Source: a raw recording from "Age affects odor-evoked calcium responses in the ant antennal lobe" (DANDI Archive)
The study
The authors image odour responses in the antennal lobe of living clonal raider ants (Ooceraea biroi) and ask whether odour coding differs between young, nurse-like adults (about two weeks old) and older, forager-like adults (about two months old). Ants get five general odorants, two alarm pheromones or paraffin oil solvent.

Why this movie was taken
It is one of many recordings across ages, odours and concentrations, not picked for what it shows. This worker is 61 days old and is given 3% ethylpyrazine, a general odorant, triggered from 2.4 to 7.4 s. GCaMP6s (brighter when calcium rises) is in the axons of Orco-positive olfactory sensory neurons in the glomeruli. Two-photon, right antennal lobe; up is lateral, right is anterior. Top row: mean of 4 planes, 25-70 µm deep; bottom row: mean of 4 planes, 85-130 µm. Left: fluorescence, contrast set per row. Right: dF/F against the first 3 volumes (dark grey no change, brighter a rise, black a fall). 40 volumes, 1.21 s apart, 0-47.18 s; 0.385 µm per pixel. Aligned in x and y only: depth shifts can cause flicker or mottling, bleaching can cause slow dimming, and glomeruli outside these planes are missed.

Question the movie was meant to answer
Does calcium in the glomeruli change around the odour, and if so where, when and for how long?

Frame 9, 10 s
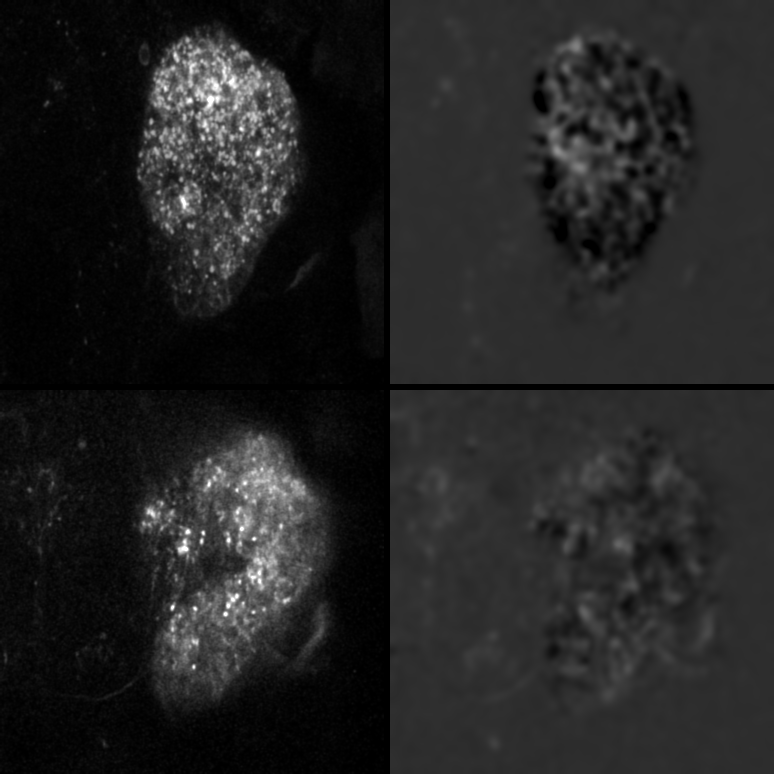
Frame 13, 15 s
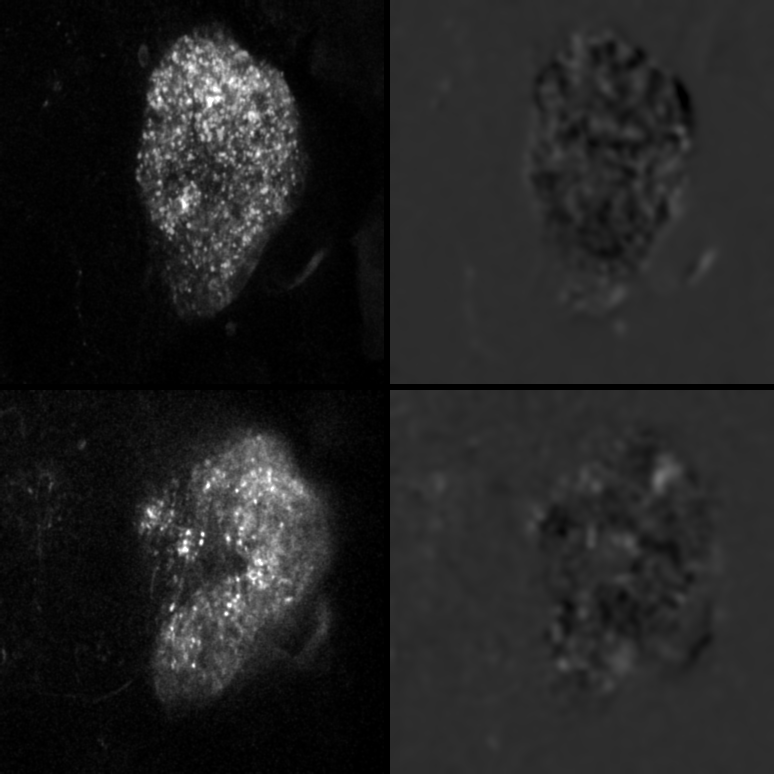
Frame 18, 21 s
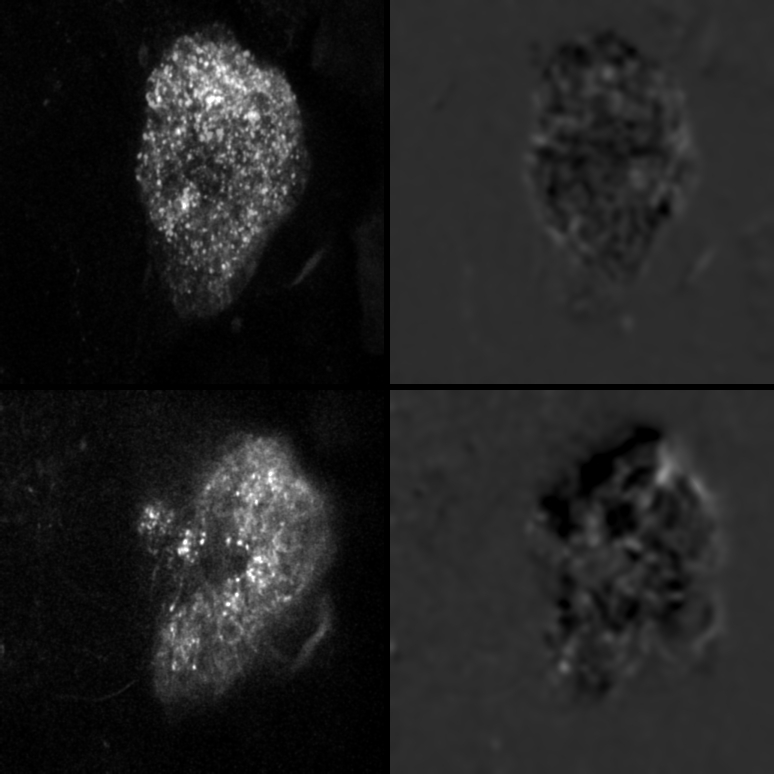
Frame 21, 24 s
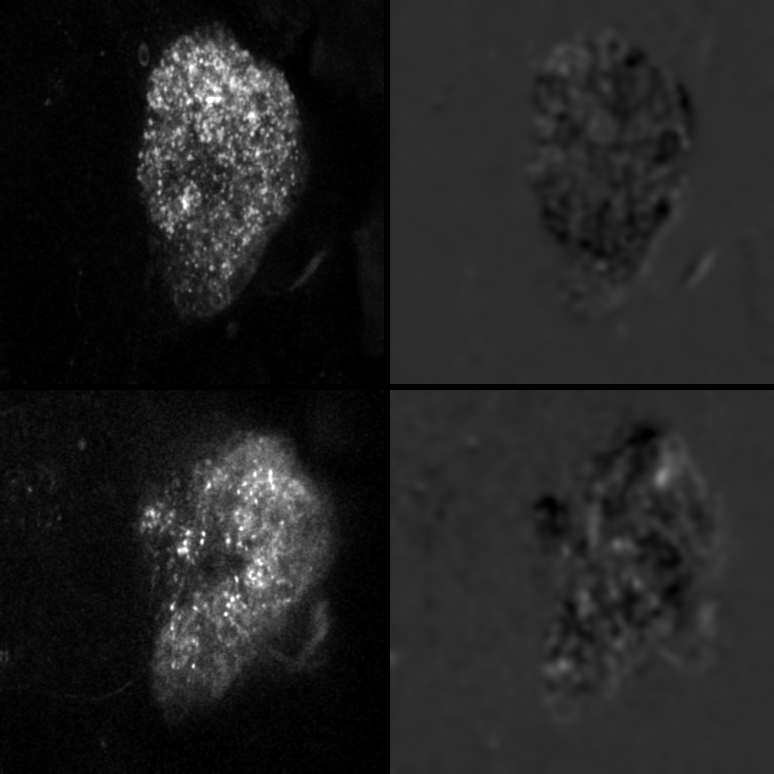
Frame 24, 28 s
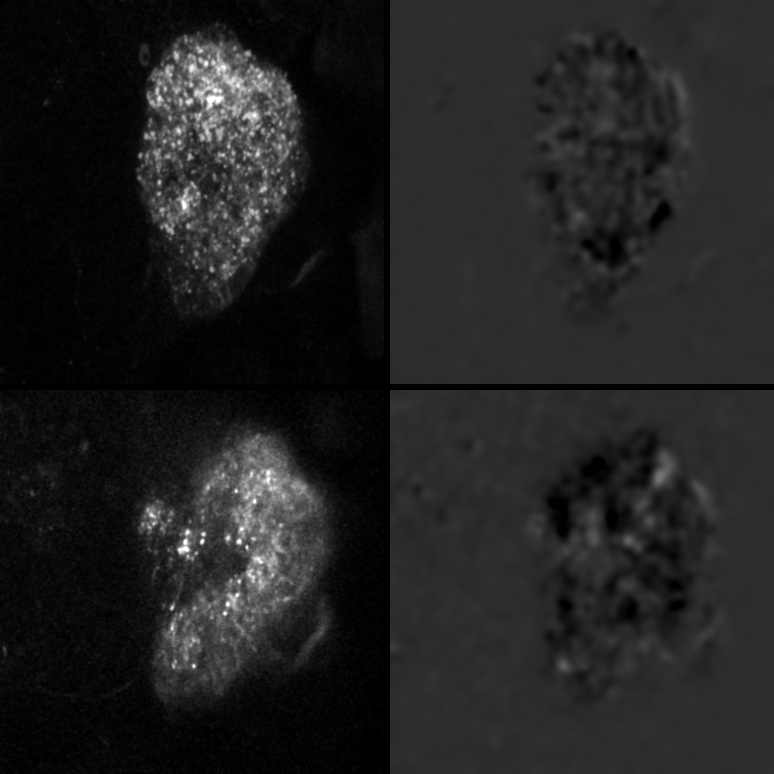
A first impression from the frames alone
One small glomerulus stays active for tens of seconds after a 5 s ethylpyrazine trigger. Seen: the spot brightens after the trigger ends. It holds a plateau near 30% above rest from about 13 to 28 s (values from my notes) and is still weakly raised at 44-46 s. It keeps its place and brightness while neighbouring tissue flips between gain and loss, and at 24 s the deep lobe is near its baseline pattern yet the rise is undiminished. Known: GCaMP6s releases calcium within about a second, so the indicator alone cannot hold the plateau. Inference: either odour lingers at the antenna, or these receptor neurons or their terminals stay active long after the stimulus and so carry a trace of recent odour. A long-lasting signal confined to one glomerulus would be a notable coding feature. Lingering odour is the simpler explanation.

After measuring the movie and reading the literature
Ethylpyrazine response spot outlasts its odour pulse
In all four trials, from three two-month-old clonal raider ants, a brief puff of weak ethylpyrazine made one small patch of smell-neuron endings brighten slowly and stay bright for over thirty seconds, but whether the odour or the neurons lingered is untested.

What cannot be tested here comes first: odour at the antenna was not measured in anything I could read, and there is no solvent trial. So the spot is seen; its cause is inferred.

The first reader saw a real signal. One compact patch near the anterolateral edge of the deep antennal lobe is flat for about 7 s, begins to brighten at 8.5 s, reaches +31% by 12 s, holds +30 to +38% to about 29 s, and is still +12 to +22% above rest at the end while the rest of the lobe dims slightly. Its centre wanders by less than 1 µm, and the rise survives in the frames best matched to baseline.

It comes back in 4 of 4 ethylpyrazine trials, from three ants of one age and one dose. Sustained onset is at 8.5-9.7 s, with hints at 7.3 s in two. The three other spots keep 59-79% of their peak at the end; this one keeps 46%. A blind search checked on held-out frames finds it in 3 of 4; in the repeat trial of the same ant it picks a jumpy edge patch instead. That patch shows what averaging four planes with no depth correction can create, so the repeats, not any one map, carry the claim. The one ethanol trial in this ant shows no spot, but a depth shift weakens it. In the other two ants the spot lies further along the anterior edge, so its identity across ants is uncertain.

The interpretation is weaker. The indicator cannot hold such a signal (established knowledge), so calcium must stay up. But the signal climbs until about 24 s, which suggests continuing drive (inference; slow recruitment could also climb). Slowness is not peculiar to it: in one young ant given strong ethanol, a spot answers by 4.8 s while the deep lobe climbs to about 18 s and is near half of that at 30 s. Against my reading, that early ethanol spot fell back sooner than the lobe, so places do differ, and constant air flow should flush odour.

The authors integrate responses to the last frame and report slow 3-hexanone decline in one glomerulus of old ants; ethylpyrazine activated none of their six focal glomeruli. In flies, prolonged receptor-axon calcium is common even with clean pulses, but mostly gone within 20 s.

I commit to a genuine ethylpyrazine response with lingering odour as the main cause (about 60%), and prolonged neuronal activity as the main rival (about 30%). A photoionisation trace would decide it.

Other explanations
1. Intrinsically prolonged firing or terminal calcium in these receptor neurons (about 30%, alone or with lingering odour). For: 4 of 4 repeats, spatial restriction, differing decay between places in the ethanol movie, and prolonged ORN-axon calcium in flies with PID-checked near-rectangular pulses. Against: climb after offset; lobe-wide slow time course with ethanol (1 movie).
2. Ordinary odour pulse with a late trigger or valve delay (under 5% as sole cause). Methods describe a 3 s delay and 5 s pulse. The ethanol spot by 4.8 s argues against later delivery, in that session. A few seconds cannot explain 30 s.
3. Depth shift, focus, averaging or bleaching artefact (about 4%). The panel averages 4 planes 15 µm apart after x-y alignment only, so a depth shift can create false spots: the edge patch in 4527 and edge and mottling peaks in the ethanol and top panels are such cases. Against it for this spot: 4 of 4 repeats, steady onset, fixed centroid, persistence in well-registered frames, raw fluorescence shows it. Correlation of spot size with image match is +0.57 in the main movie, -0.04, -0.24 and -0.32 in the others.
4. Spontaneous or air-flow response (about 2%). Against: onset follows odour in 4 of 4; absent with ethanol in 1 of 1. No solvent trial.
5. Slow circuit feedback onto terminals: possible, untested, counted in rival 1.

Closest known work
Nearest opened: PMC5960692. Same: calcium in insect receptor axons outlasting the odour; 'prolonged' responses have a median share of 27% in Drosophila ORN axons. Differs: PID-checked pulses; most positive ORN responses back to baseline within 20 s; post-odour ORN patterns not odour-specific or reproducible, judged no sensory memory. Left as new: only that in three ants a similar spot stays up over 35 s after weak ethylpyrazine, and repeats; cause open.
PMC11265976 (opened). Same: dataset, indicator, cell type; ethylpyrazine responders counted; slower decline for 3-hexanone in PGb with age. Differs: no description found of a long ethylpyrazine response.
PMC3499765 (passages opened). Same: receptor-neuron kinetics depend on receptor type. Differs: spikes, short pulses, flies; notes odour clearing as a challenge.
PMC11449909 (abstract only): moth receptor neurons code pulse duration; uses a device for sharp pulses.
PMC13733831 (opened, no matching passage): spontaneous activity in developing ant sensory neurons.
The earlier raider-ant study cited as ref. 18 was not found by search, and the id I tried was not in the collection; its time courses were not checked, so novelty is not established.

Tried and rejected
Depth or focus artefact: tested by ring normalisation, centroid stability, image correlation, held-out selection and the same-ant ethanol trial; unlikely for the spot, though such artefacts do produce other peaks. Flat plateau: rejected; it climbs, then decays. Persistence confined to one glomerulus as a special property: not supported; it is the only clear responder in the planes shown (8 of 33), with no fast comparator. Top panels gave no steady responder by held-out search; their peaks were near or below the maximum elsewhere and moved with the baseline chosen. Same glomerulus across ants: cannot tell. In 4527 (same ant) the place matches within about 10 px; in the other two it lies at row 125-134 along the anterior edge. The script in a check failed on the ethanol movies and was redone in a check.

